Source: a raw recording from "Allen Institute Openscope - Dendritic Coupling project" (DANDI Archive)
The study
Two depths of visual cortex are imaged at once in awake, head-fixed mice, free to run on a wheel, to ask whether coupling between apical dendrites and cell bodies of pyramidal neurons depends on how well visual input matches predictions. Mice were habituated to Gabor sequences and natural movies whose patterns were violated in later sessions.

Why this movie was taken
One of many sessions, not selected for its content; this excerpt has no violations. Female mouse 655580 (Rbp4-Cre;Camk2a-tTA;Ai93, 106 days), anteromedial visual area. Two-photon GCaMP6f in layer 5 pyramidal neurons; brighter means higher calcium. Left: nominal depth 19 µm, aimed at apical dendrites. Right: 349 µm, aimed at cell bodies. Bright cells can ghost at the same spot in the other panel. Blank screen 0 to 9.8 s, then Gabor sequences to 50.1 s (four 0.3 s images plus 0.3 s blank, every 1.5 s). Mean running speed (2.5 s bins) is 0 to 1 cm/s until 12.5 s, 2 to 12 cm/s from 12.5 to 40 s, then 0. Recorded at 9.5 Hz, three raw frames averaged per frame (about 0.32 s), blurring fast events. Motion-corrected and denoised by the authors; fixed contrast set separately per panel, gamma 0.7; scale not recorded; orientation may be rotated or mirrored.

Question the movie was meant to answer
Does activity in either plane change with the visual sequences or running, and is it related between planes?

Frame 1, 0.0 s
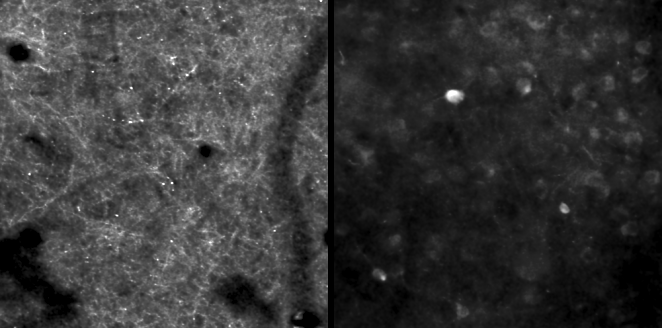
Layer 5 pyramidal neurons span the cortical depth: their cell bodies lie deep, and each sends an apical dendrite up to branch into a tuft in layer 1. In other work, basal dendrites gather mostly local and feedforward input, while tufts receive long-range feedback and neuromodulation. Sodium spikes can travel back up the trunk, and calcium spikes near the tuft can drive bursts at the soma, so the two compartments may be coupled or act separately. GCaMP6f reports the resulting calcium rises. The experiment asks whether expected Gabor sequences and running change either compartment, and whether they change together.

At this moment the screen is blank and the mouse is nearly still. The superficial plane holds a dense felt of fine processes with bright puncta, probably dendrites cut in cross-section or varicosities, interrupted by unlabelled blood vessels. In the deep plane most somata are dim, several of them rings because the indicator is largely excluded from the nucleus, which suggests low calcium. A few somata are much brighter, one of them filled throughout; they could be firing or simply carry more indicator, sometimes with nuclear filling. One frame cannot separate these, nor link any tuft branch to its soma.

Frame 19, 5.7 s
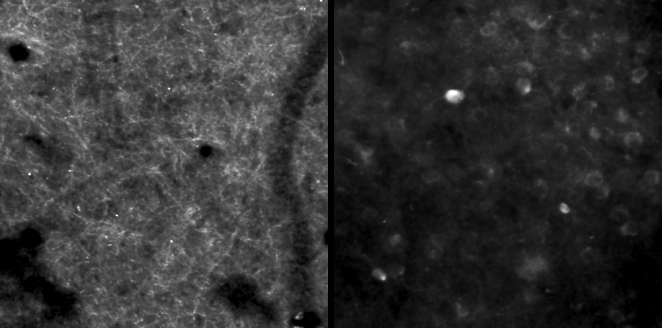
Sparse, spontaneous activity is running through both compartments while the screen stays blank and the mouse barely moves. Many tuft puncta that were bright at the start fade within about 1.5 s, so part of that signal was brief local calcium rather than fixed structure. In the deep plane, a thin beaded process, perhaps an axon collateral, starts to light at 1.3 s together with short branches and a diffuse patch larger than a soma; a separate thin neurite follows at 2.2 to 2.5 s. The processes largely fade by 2.8 s, whereas the patch peaks at about 2.2 s and dims over several seconds.

The superficial plane has a brief match: several short tuft segments, some of them over the region of the patch, flash at 1.3 to 1.6 s and are dark by 1.9 s, before the patch peaks. One neuron firing a burst could explain all of this, since thin neurites clear calcium faster than a large soma, and the patch could be a soma out of focus. However, no continuous link is visible, one coincidence cannot prove identity, and a glial domain is possible if the indicator is misexpressed. The brightest somata stay steady, favouring high or nuclear-filled indicator over discrete firing bouts.

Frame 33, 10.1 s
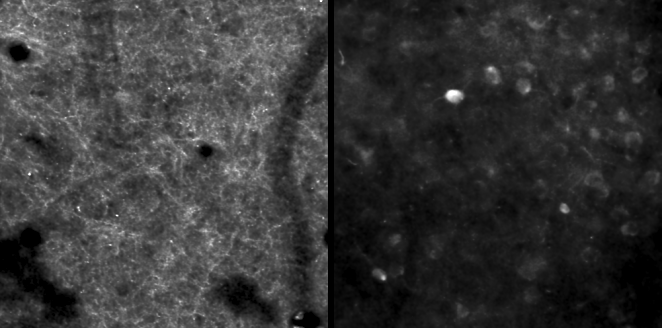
The neurons keep producing brief, separate bouts on the blank screen. A tuft branch lights up by 6.9 s, dips at 7.6 s, brightens again from 7.9 to 8.5 s and is dark by 9.5 s; two rises along the same branch suggest repeated spike bursts or dendritic calcium plateaus. A deep process at a different lateral position, so not a ghost, brightens over the same interval with the same dip. That shared double rise makes chance coincidence less likely and favours one neuron, or two driven together, though no link is traced. Other somata flash singly, at 6.3 and 7.6 s.

At 10.1 s, about 0.3 s after the Gabors begin, one ring-shaped soma brightens while most neighbours do not. It had also risen weakly at 7.6 s, so this may be spontaneous.

The brightest soma shows no clear firing bout. Its unsaturated rim varies by only about 5%, and the faint ghost at its spot in the tuft plane was already present at the start, brightening slowly rather than in step with the rim.

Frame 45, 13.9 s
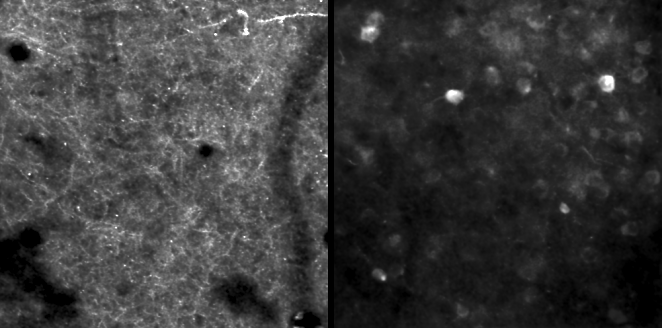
Both compartments turn noticeably more active at 13.2 to 13.9 s, around when running begins, after little response to the first Gabor sequences. One ring-shaped soma has risen to about half its peak by 13.2 s and is intensely bright at 13.9 s, joined by two adjacent somata far across the deep plane, consistent with strong firing. In the tuft plane, small segments light up at 13.2 s; one long branch starts at 13.6 s and by 13.9 s is brilliant along much of its visible length. Such a spread suggests a dendritic calcium spike or bursts of back-propagating spikes rather than a few synaptic inputs. The branch matches no deep structure, so it is not a ghost. It begins roughly half a second after the ring-shaped soma and closer to the onset of the adjacent somata, so either the soma's first spikes failed to invade it or it belongs to another cell.

Running probably contributes through arousal-linked neuromodulation, but a single onset during visual stimulation cannot show that.

The soma active at 10.1 s peaks at 10.4 s, skips the second sequence, and rises again just before the third, which favours spontaneous firing. The deep neurite seen at 2.5 s also flashes again, at 12.3 to 12.6 s.

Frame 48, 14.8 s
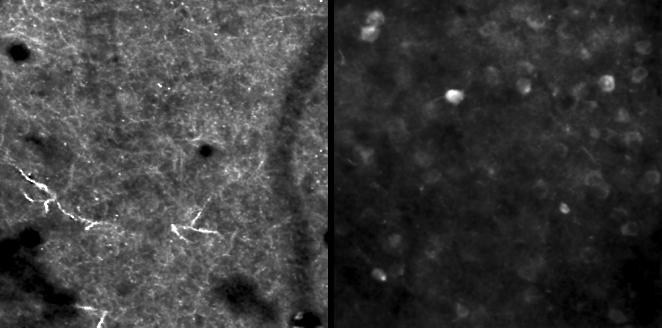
A second, apparently separate tuft event begins as the first ends. The branch that was brilliant at 13.9 s fades at 14.2 s and is nearly gone by 14.5 s, while the ring-shaped soma peaks at 14.2 s before declining. That order of decay would fit one cell, since thin dendrites clear calcium faster than somata, but the soma's earlier onset makes the pairing weak.

Other dendrites start rising at 14.5 s and are intense by 14.8 s: a long forked branch, a second V-shaped cluster and a short segment near the field's edge. Their shared onset suggests one tuft weaving in and out of the thin optical plane, invaded by a regenerative calcium spike or back-propagating bursts, although several synchronous cells are possible. Averaging hides the direction of spread. No sharply focused soma in the deep plane rises in step, but a faint, broad glow lying laterally among these branches does; it could be their parent soma or trunk region out of focus, although it is weak and untraced.

The onset falls near the fourth sequence's start, about 14.3 s, during running, so neither cause can be isolated.

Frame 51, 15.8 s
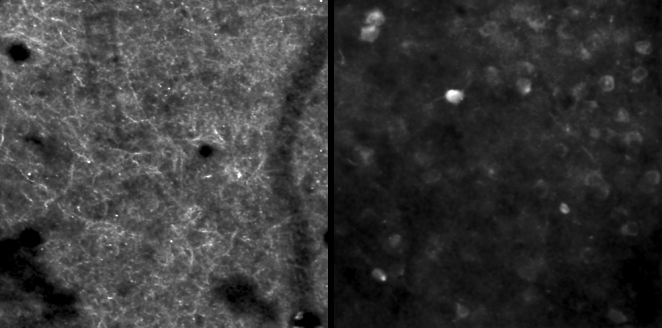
The second tuft event ends as a unit. The forked branch, the second cluster and the segment near the field's edge all stay intense through 15.1 s, drop sharply by 15.4 s and are almost gone by 15.8 s. Shared decay, after a shared onset, strengthens the case for one tuft driven by a brief regenerative event or spike burst, with calcium then cleared quickly from thin dendrites; synchronous cells remain possible. The ring-shaped soma keeps dimming throughout, so it was apparently not re-engaged and is an unlikely parent.

At 15.8 s the tuft plane shows a different pattern: several scattered fine processes and a few small segments near a vessel brighten, mostly weakly. This could be modest input or spiking in several cells, or a slight focal shift during running. One ring-shaped soma near the deep plane's edge also rises modestly over 15.4 to 15.8 s, without an identifiable partner. The fifth sequence is only just beginning, so it cannot explain a rise already under way.

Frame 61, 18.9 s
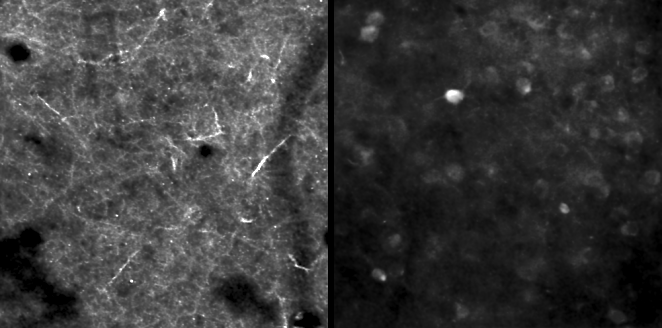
The two compartments first fire together, then the tufts produce a broad event while the somata stay mostly quiet. The scattered processes that were rising at 15.8 s peak at 16.1 s as a long beaded branch, short pieces around the small vessel and a fork lower in the tuft plane, and are nearly gone by 16.7 s. In the same frame a dim soma at the deep plane's corner jumps to near its peak, brightest at 16.4 s and faint by 17.3 s, consistent with a spike burst; the two adjacent somata also rise at 16.1 s. With three somata active at once, and the corner cell lying far from the branches laterally, no parent can be assigned.

The tufts then stay quiet until 18.3 s, despite running and two sequences, so neither recruits them reliably. A beaded branch and a thick branch near the large vessel start at 18.6 s, and by 18.9 s many segments blaze across the field, including an angled branch beside the small vessel. This suggests regenerative spikes or back-propagating bursts in one broad tuft or several synchronous ones; a focal shift alone is unlikely. One central soma starts to brighten modestly, a possible but unproven partner. The seventh sequence starts about 18.8 s, too late to explain the first branches.

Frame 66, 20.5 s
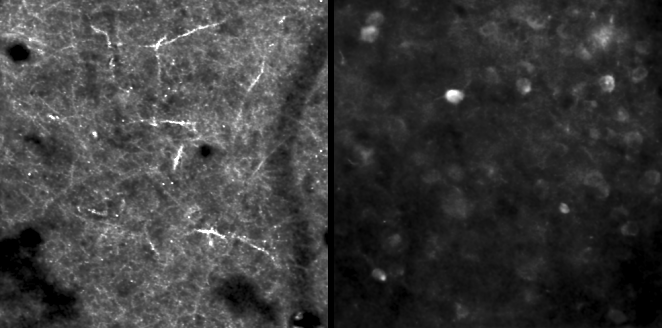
The tufts run two events back to back, and the first now looks like more than one unit. The beaded branch and the small segments near the large vessel fade by 19.2 s, while the angled and thick branches stay bright or strengthen, drop by 19.5 s and are nearly gone by 19.9 s. This staggered decay favours at least two cells, or separately active branches, over the single broad tuft I allowed. The central soma lies laterally among the later branches, peaks with them around 19.2 s and fades slightly more slowly, as a parent soma would, strengthening it as a candidate partner.

A different set of dendrites rises faintly at 20.2 s and blazes by 20.5 s, including a forked branch, consistent with another regenerative spike or back-propagating burst. Deep down, a ring-shaped soma is already up at 19.9 s. Two other patches rise with the tuft, both probably out of focus: a bright one near the edge and a dimmer, compact one lying among the active branches. The second is the better placed of the two as a parent soma, but none is traced. The rise begins around the blank before the eighth sequence (about 20.3 s), so it fits no clear visual trigger.

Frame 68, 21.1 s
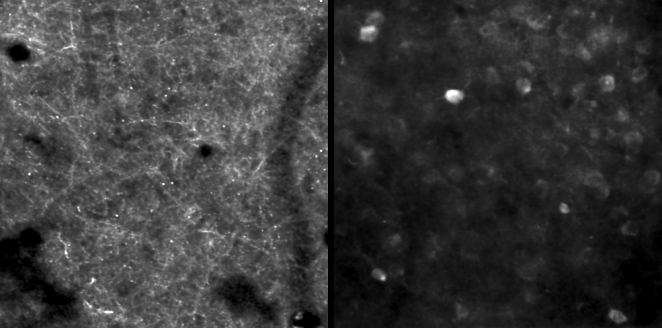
The tuft event ends as a unit while a different set of neurons becomes active. The forked branch, the thick segment near the small vessel and the other branches all dim by 20.8 s and are nearly gone by 21.1 s, consistent with one brief regenerative event or spike burst in a single tuft, or in synchronous cells. The bright diffuse patch near the edge fades in step, so it could equally be thin dendrites around a cell. The dimmer patch lying among the branches is still at its peak at 20.8 s and halves by 21.1 s, the slightly slower clearance expected of a soma, which keeps it the better candidate. The ring-shaped soma dims less than either patch.

A separate small branch beside the upper vessel, across the tuft plane from the large vessel, lights by 20.8 s. Short segments near the large dark area brighten by 21.1 s. The deep corner soma that burst at 16.4 s rises again as those segments do, but none of the branches that accompanied its first burst returns, so that earlier match was probably coincidence, and the present one may be too. These rises fall within the eighth sequence, during running; a single occurrence cannot show a visual response.

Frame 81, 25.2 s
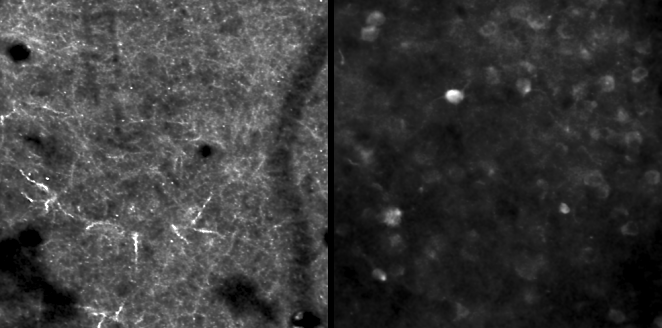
The tufts keep producing short events, and two of them re-use branches seen before. At 21.4 s branches near the large vessel and around the small vessel light with a diffuse deep patch lying close beneath the latter, and fade by 22.1 s. The corner soma stays bright until about 22.1 s. The ninth sequence passes with little more than one forked branch beside the upper vessel at 22.7 to 23.3 s, despite running, so stimulus and locomotion together do not recruit these tufts reliably.

At 24.0 to 24.3 s the branch set that blazed at 20.5 s returns, and the compact deep patch lying among it returns with it. This repeat makes one neuron seen at two depths more plausible than chance, although no trunk is traced. Two adjacent deep somata also rise, but they lie far away.

A short vertical branch and edge pieces light at 24.9 s, and by 25.2 s the long forked branch, V-shaped pair and edge segment of 14.8 s blaze again, consistent with a dendritic calcium spike or back-propagating burst. A deep patch lies between the two groups. It starts at 24.9 s with the vertical branch, which it fits better in time. The eleventh sequence starts about 24.8 s, so a visual contribution is possible but unproven.

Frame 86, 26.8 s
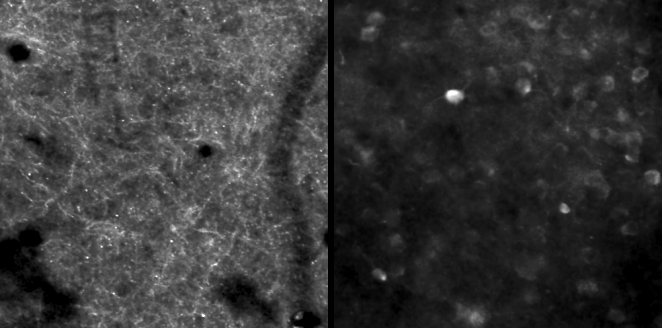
The tuft event breaks into parts that end at different times, which points to more than one cell. The deep patch dims by 25.5 s and is nearly gone by 25.8 s, slightly behind the short vertical branch, so those two may belong together. The long forked branch and the V-shaped pair instead strengthen at 25.5 s and fade only at 26.2 s. A parent soma would normally clear calcium more slowly than its thin dendrites, so this patch is an unlikely soma for them. A faint, broad deep glow among those branches, also seen with them at 14.8 s, rises again with them and outlasts them to about 26.5 s, as an out-of-focus soma might, making it the better candidate.

Another set of branches, including one beside the large dark area, is bright at 26.2 to 26.5 s and largely gone by 26.8 s; it overlaps the late part of the glow, so the slow decay is not proof. As the tufts quieten, an edge soma and a diffuse patch elsewhere brighten deep down from 26.5 s, with no strong tuft partner. The twelfth sequence began about 26.3 s, so a visual contribution is possible but unproven.

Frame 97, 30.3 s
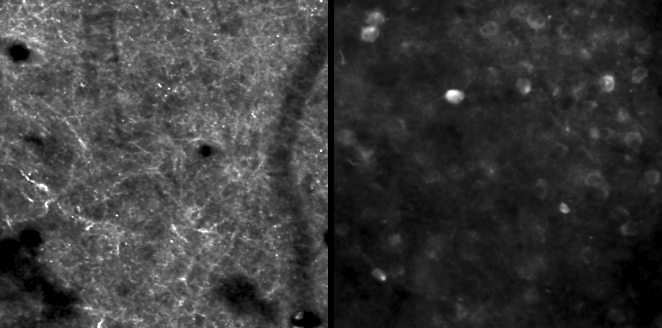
One set of tuft branches is being recruited repeatedly. The long forked branch and V-shaped pair, active together at 14.8 and 25.5 s, rise again by 28.1 s, blaze at 28.4 s, largely fade by 29.0 s and return at 30.3 s, each time with a segment at the field's edge. Four joint events favour one neuron's tuft over chance synchrony, probably through regenerative spikes or back-propagating bursts. The faint, broad deep glow among these branches brightens weakly each time, which supports one cell seen at two depths, though no trunk is traced. A smaller deep patch peaks at 28.1 s but does not return at 30.3 s, so it is only a weak partner. The two rises fall at different phases of the thirteenth and fourteenth sequences (starting 27.8 and 29.3 s), arguing against simple time-locking.

The short segments that flashed at 1.3 s also recur, at 27.1 s, but the large deep patch that followed them then does not, so it is unlikely to be their soma. Other branches are active at 27.4 s and 29.0 s. The latter appear near a deep edge patch that outlasts them, as a soma would. One of two adjacent somata climbs from 28.1 to 29.6 s, remaining bright at 30.3 s, without a clear tuft partner.

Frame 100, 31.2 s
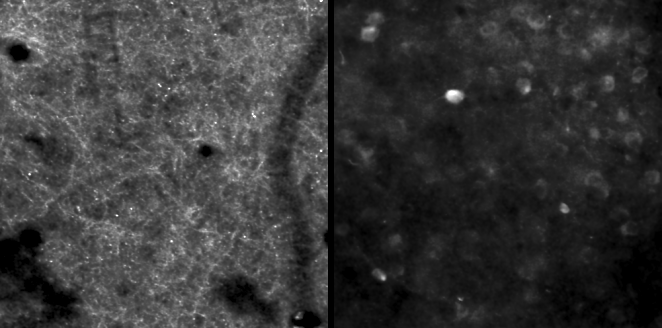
The recruited tuft event spreads to more branches and then clears together. At 30.6 s the forked branch, the V-shaped pair and the segment at the field's edge have all dimmed only slightly, by similar fractions. An oblique beaded branch between them, a branch near the upper vessel and a short piece beside the large dark area strengthen, so other cells or branches join late. All drop sharply by 30.9 s and are near baseline by 31.2 s, consistent with brief regenerative or back-propagating spikes. The shared decay of the recurring parts supports the single-tuft reading.

The ring-shaped soma that was intense at 13.9 s peaks at 30.6 s and dims as the tufts clear, matching in time but lying far laterally, and the branch it accompanied at 13.9 s does not return. A diffuse deep patch near the edge, probably out-of-focus neurites or a soma, brightens only at 31.2 s. It accompanied tuft branches at 20.5 and 21.8 s but now rises without them, so those branches are not invaded every time, or the patch contains more than one cell. It follows the fifteenth sequence's start (30.8 s), but one coincidence cannot show a visual response.

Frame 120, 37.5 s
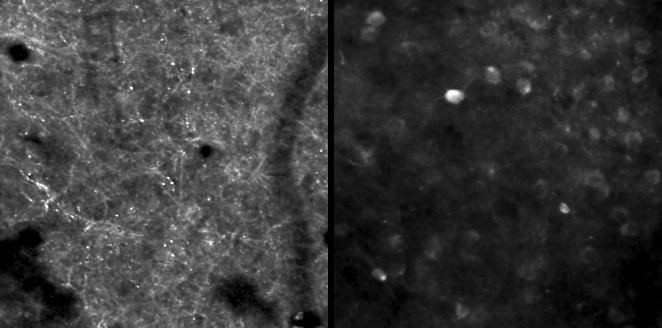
The two compartments overlap once and then take turns. The tufts are quiet at 31.8 to 32.2 s, but two oblique branches and a short vertical one light at 32.8 to 33.1 s as a soma at the deep plane's edge brightens; they clear by 33.4 s while the soma fades more slowly, as one cell would, although they lie apart. Deep somata then fire with little tuft activity: a triangular soma near the edge peaks at 34.0 s and two adjacent somata are bright by 34.4 s, consistent with spike bursts. The edge soma rises again at 35.3 to 35.6 s without its oblique branches. The tuft plane gains mainly an edge segment and a row of beads that persists to 37.5 s, suggesting axonal varicosities or a thin dendrite kept active by repeated spikes, although a slight focal shift could contribute.

At 36.6 s branches around the upper vessel and an oblique beaded branch light up, and fade by 37.5 s. The recurring forked branch above the large dark area then blazes, but its V-shaped partner stays dark. So they are separable: either different cells that often fire together, or one tuft with a branch-restricted event. One deep soma peaks earlier, at 37.2 s, and far away laterally. These sets straddle the nineteenth sequence's start (36.8 s), arguing against a shared stimulus-locked response.

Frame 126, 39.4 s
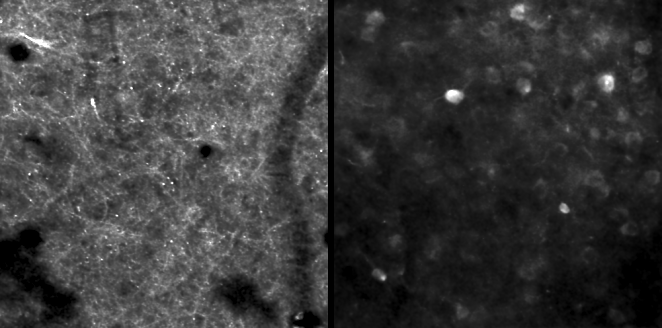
The tufts finish one short event, start a second elsewhere and fall quiet before somata in the deep plane fire. The forked branch above the large dark area, brilliant at 37.5 s, is nearly gone by 37.8 s, just as a separate pair beside that area lights up; this pair clears by 38.1 s. Such quick handovers suggest brief regenerative or back-propagating spikes in different cells or branches. The deep soma active at 37.2 s dims gradually, but it peaked before the forked branch and lies far away laterally, so a link is doubtful.

After a lull, one soma near the deep plane's edge rises at 38.8 s and peaks around 39.1 s, probably a spike burst without a strong tuft partner. A ring-shaped soma starts at 39.1 s and is intense by 39.4 s, when a branch beside the upper vessel and a short separate segment blaze. Their timing matches, but they lie far apart, and this soma was bright at 14.2, 20.2 and 30.6 s without either dendritic piece, so coincidence or inconsistent invasion of the tuft is at least as likely. These rises begin at different phases of the twentieth sequence (starting about 38.3 s), so a visual contribution is possible but unproven.

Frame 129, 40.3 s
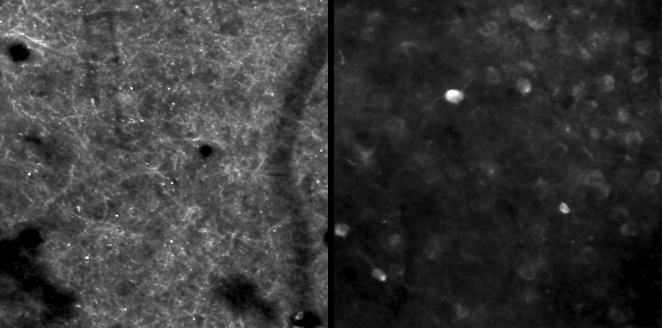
The tuft branch beside the upper vessel and the separate short segment stay active together through 40.0 s and fall sharply by 40.3 s. This joint ending suggests two pieces of one tuft, sustained for several frames by repeated back-propagating spikes or a dendritic plateau, although two synchronous cells are possible.

The ring-shaped soma that rose with them is already dimming at 39.7 s and much weaker at 40.0 s, while both dendritic pieces remain bright. A parent soma would normally clear calcium more slowly than thin branches, so this order further weakens the timing match at 39.4 s, unless the tuft stayed depolarised after the soma stopped firing. The soma that peaked near 39.1 s has also quietened by 39.7 s.

The soma at the deep plane's edge that fired at 32.8 to 33.1 s lights up again by 40.0 s and stays bright at 40.3 s. The oblique tuft branches that accompanied that burst stay dark, as they did at 35.6 s, so either they belong to another cell or the soma's spikes do not always invade them. The twenty-first sequence starts about 39.8 s, just as running is ending, so neither influence can be isolated.

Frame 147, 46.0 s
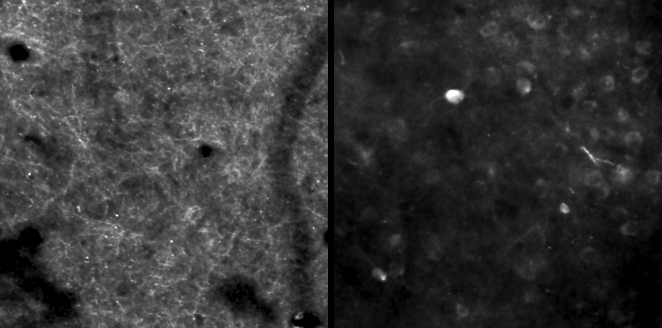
Tuft activity becomes sparser once running stops, which fits reduced arousal, but a strong event still occurs, so running is not required. The edge soma quietens by 41.3 s. At 41.9 to 42.6 s tuft branches blaze around both small vessels, then return to near baseline by 42.9 to 43.2 s, consistent with regenerative or back-propagating spikes. A faint, diffuse deep patch rises and falls with them beneath one branch; it may be an out-of-focus soma or dendrites, but no trunk is traced.

The deep plane gives the clearest structural pairing so far. A forked neurite, which had also flashed at 2.5 and 12.3 s, peaks at 42.9 s and again at 45.7 s. The blurred soma-like patch at its end peaks one frame later each time, at 43.2 and 46.0 s, and after the first rise it clears more slowly, as a soma should beside its thin dendrite. Repetition, near-contact and this order suggest one neuron, without an obvious tuft partner. Between these events, three separate somata brighten at 44.8 to 45.1 s with the small tuft segments near the large dark area that had lit at 21.1 s, and fade by 46.0 s. Gabors continue throughout, but different cells respond at different phases, so no shared visual locking is evident.

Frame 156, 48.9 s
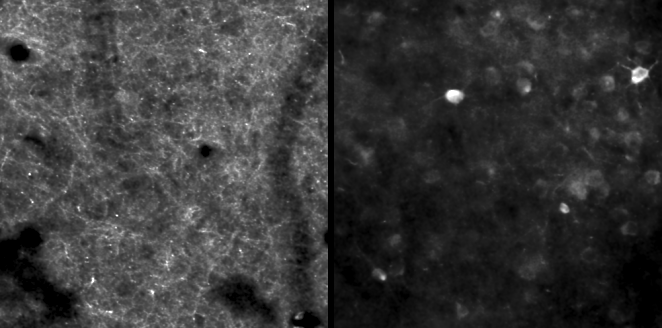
Brief bouts continue while the mouse is still, ending with a deep neuron firing strongly. By 46.7 s the forked neurite is back near baseline while its soma-like patch keeps about two thirds of its signal, the slower clearance expected of a soma, which supports their pairing. A tuft branch beside the large dark area is bright at 46.3 to 46.7 s and mostly gone by 47.0 s, when a long branch and short pieces near the large vessel peak, probably through regenerative or back-propagating spikes. These are branches that were active at 20.5 and 21.8 s, and the diffuse deep patch beneath the short pieces rises with them for a third time. That favours one cell, although the patch has also risen without them and no trunk is traced.

By 48.9 s, a ring-shaped soma that was dim at 48.5 s is brilliant, with several proximal dendrites visible, consistent with a spike burst raising calcium in both. Small tuft segments appear simultaneously at a nearby lateral position, a plausible but unproven partner. The recurring segments near the large dark area and a growing deep patch were already active at 48.5 s, before the twenty-seventh sequence (about 48.8 s), so they were not triggered by it; the ring-shaped soma had little time to respond.

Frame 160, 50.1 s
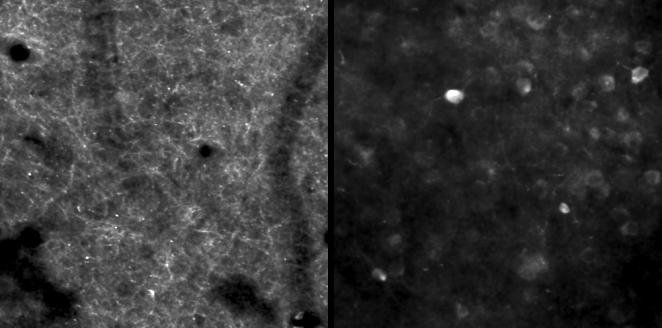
The ring-shaped neuron finishes its burst and gives one of the better soma-tuft candidates so far. Its soma brightens further at 49.2 s, stays saturated through 49.5 s, then falls steadily by 50.1 s as its proximal dendrites fade, consistent with spiking stopping and calcium being cleared. A beaded tuft branch at a nearby lateral position blazes at 49.2 s, is down by half at 49.5 s and nearly gone by 49.8 s. That order fits back-propagating bursts reaching a thin dendrite that clears calcium faster than its soma. The round glow inside the large vessel is the soma's ghost, but the branch has a different shape and place; no trunk is traced, and this is a single event.

A distant tuft branch also lights at 49.2 s and fades by 49.8 s, so other cells or tufts are active. The deep patch from 48.9 s is about half faded by 49.5 s, as the large diffuse patch that glowed for seconds after 1.3 s lights up again and slowly dims. The short tuft segments that preceded it then stay dark, so they are probably not its dendrites. The mouse stays still during this twenty-seventh sequence, so running is not required, and one coincidence cannot show visual driving.

